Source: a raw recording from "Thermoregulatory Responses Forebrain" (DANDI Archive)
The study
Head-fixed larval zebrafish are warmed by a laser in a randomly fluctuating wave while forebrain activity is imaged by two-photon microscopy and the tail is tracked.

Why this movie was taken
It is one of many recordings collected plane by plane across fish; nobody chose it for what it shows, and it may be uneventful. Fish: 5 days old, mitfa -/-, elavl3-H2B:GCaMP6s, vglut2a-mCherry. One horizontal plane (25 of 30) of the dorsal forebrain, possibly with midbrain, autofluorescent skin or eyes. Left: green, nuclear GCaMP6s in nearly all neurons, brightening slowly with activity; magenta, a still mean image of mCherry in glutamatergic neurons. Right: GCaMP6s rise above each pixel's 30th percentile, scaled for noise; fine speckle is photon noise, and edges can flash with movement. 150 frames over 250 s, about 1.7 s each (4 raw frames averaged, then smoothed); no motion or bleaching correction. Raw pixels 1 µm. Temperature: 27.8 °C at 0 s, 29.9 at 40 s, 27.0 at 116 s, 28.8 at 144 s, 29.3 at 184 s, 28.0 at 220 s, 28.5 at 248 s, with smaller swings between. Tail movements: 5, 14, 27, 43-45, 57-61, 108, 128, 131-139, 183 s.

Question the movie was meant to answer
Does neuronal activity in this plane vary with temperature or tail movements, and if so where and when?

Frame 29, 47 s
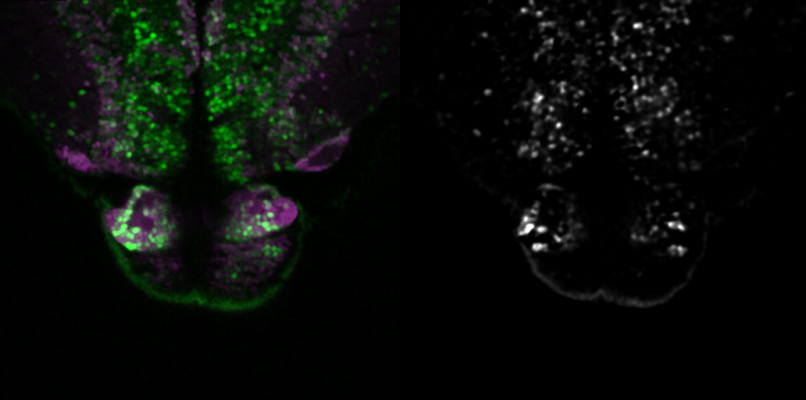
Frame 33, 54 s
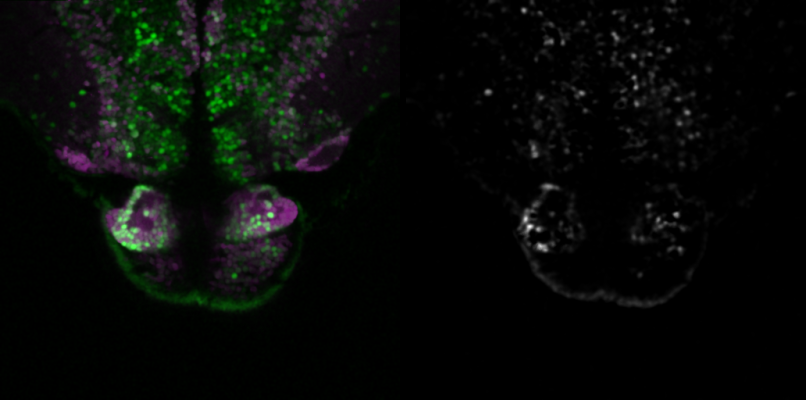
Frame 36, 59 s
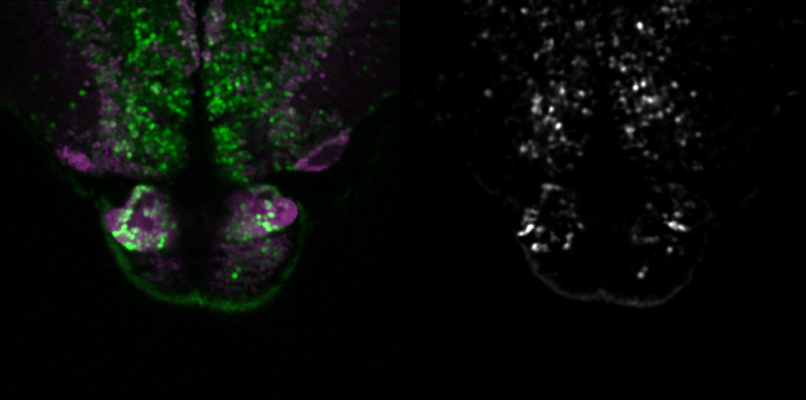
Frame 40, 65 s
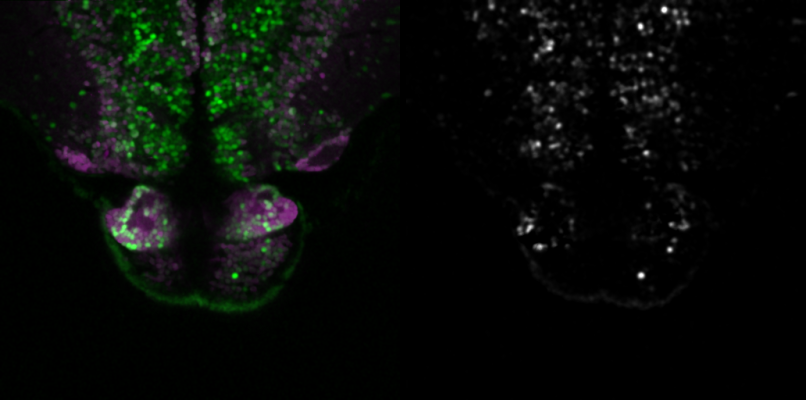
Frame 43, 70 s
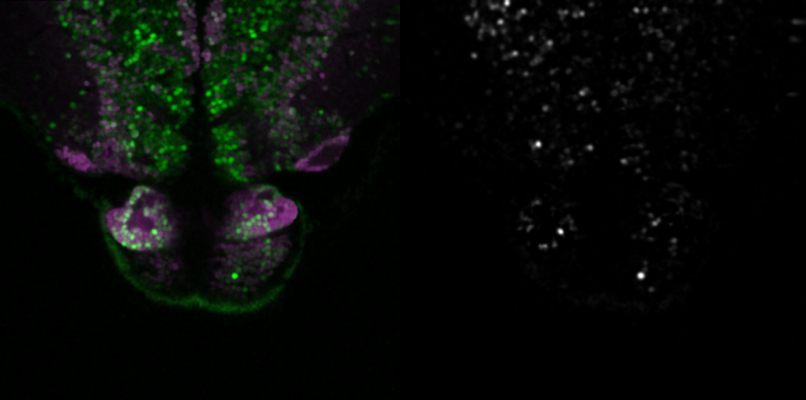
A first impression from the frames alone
Paired outer midbrain groups near local warm peaks: possible warm counterpart to the cooling-phase hind-edge groups. Seen: the left pair lights in nearly the same place at 42, 102-106, 128-134, 200, 228-235 and, weakly, 250 s. The right group appears with it at 102-106, 128-129, 200 and 228 s. Most of these times lie near local warm maxima, and both groups are weak or absent in the cool frames at 116-124, 156-171, 213-220 and 240 s. Most have no swim or come before one. The notes mention outer-edge cells once, at 126 s, but not this recurrence. Inference: the cells could be warm- or warming-responsive, opposite in phase to the hind-edge groups. Against this, the groups are not clear near the 144 s peak and only doubtful on the left at 184 s, and plane position also follows temperature.

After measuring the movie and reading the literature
Two brain cells follow recent warming, not warmth
In one young zebrafish, two or three neighbouring cells at the left side of the brain behind the habenula lit up a few seconds after 8 of 12 bouts of warming, including three without swimming, but a matching group on the right was not established.

The claim of a paired, bilateral warm-responding group did not survive; a small left-sided one did. Two tests that it needs could not be run: an mCherry time course (only a still image is given) and neighbouring planes of this fish.

Just behind the left habenula, two or three touching nuclei brighten together up to threefold, near 42, 60, 106, 133, 183, 200, 232 and 247 s, and sit below baseline in cool troughs. All 8 peaks of the clearest nucleus follow a bout of warming by 1-11 s; it answers 8 of 12 bouts, against at most 7 for shifted events. Its touching neighbour answers 6 of 12, which is not significant by that count, although its trace correlation with warming is as strong (0.79). The missed bouts include one fast one at 21 s, so speed of warming alone does not decide the response.

These cells follow recent warming better than warmth: 0.78 with warming five seconds earlier, 0.46 with temperature. The clearest nucleus ranks first of 331 cells and stays so after removing image shift, skin brightness, focus and swims. Swimming contributes: a swim-only linear model does slightly better than temperature alone (0.52 against 0.46), and both together do best (0.68). Yet only 3 of 8 peaks coincide with swims, and the warming correlation is 0.86 in the last, swim-free minute. Hind-edge cell (65,24) runs opposite (r -0.78), as the first reader inferred.

On the right, the mean follows the left pair (0.77), but image-movement measures explain 59% of its variance, its brightest cell is active at two cool minima, and only 1 of 13 cells in the area exceeds a warming correlation of 0.5.

One of three other fish opened shows a comparable level. There 3 of 8 cells on the right follow warming, a share 3.3% of random windows match, but the left is unremarkable and contains opposite cells (1 of 9 and 3 of 9). The sides are thus reversed between fish, and warming-locked cells lie elsewhere in every plane. A fixed position is not shown.

The nearest paper opened, PMC10310322, uses these data and already reports heating-responsive and mixed temperature-swim neurons across the brain. What is left as new is the place of one left pair in one fish. That they are warming-responsive neurons is likely; their input, type and brain region are untested.

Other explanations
1. Motor or arousal signal (15%). For: swim-only cross-validated r 0.52, higher than temperature-only 0.46; cells following swims correlate with the pair. Against: only 3 of 8 peaks at swims, 5 of 9 swim bouts unanswered, r 0.86 with warming after 190 s without swims.
2. Plane movement following temperature (under 5% left, about 30% right). For: nuisance explains 39% of left, 59% of right variance; skin r 0.38, pallium r -0.51; 0.3 px sideways shifts near 232 and 247 s. Against, left only: two- to threefold rise, nearby nuclei not rising, e.g. (124,143) r -0.15, shift near 218 s without response, partial r 0.70, real-time stabilisation in Methods. Decisive mCherry time course not available: the magenta image is still.
3. Absolute warmth (under 10%). Against: activity collapses between 42 and 60 s while T stays above 29.2, and is strong at 132 s near 28.2.
4. Chance alignment or selection (5%). The cell was pre-picked by the first reader for its warm-peak timing; shifted traces do not match it, and both halves agree.

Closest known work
PMC10310322 (opened): the nearest; same data, same cell classes (heating-velocity and mixed temperature/swim neurons, broadly distributed). Left as new: only the position of one left pair in one fish, not described in the passages read.
PMC5670518 (not opened, abstract): anterior thalamic nucleus carrying light signals to the habenula; different stimulus.
Haesemeyer et al. 2018, cited in the source Methods, is a likely earlier report but was not found; untested.

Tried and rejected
Zero-lag T (0.46) and dT/dt (-0.11) fit poorly; high-pass T at most 0.69. mCherry ratio impossible. Right group as one unit rejected. 'Fixed position in both hemispheres across fish', kept in my first draft, withdrawn after the random-window test. Hypergeometric p of 0.008 for the second fish's right box is post hoc; pooled boxes 0.02, random windows 0.033. Temperature ridge scores are often negative across cells. Circular shifts limit p to about 0.008.
Processing: right panel not used for measurement. Green was taken from 8-bit images with gamma approximately undone. Averaging four raw frames and 1-2-1 smoothing blur timing by a few seconds and merge peaks; they cannot create eight separate rises in one spot and not in its neighbours. One 250 s excerpt of one plane limits generality.

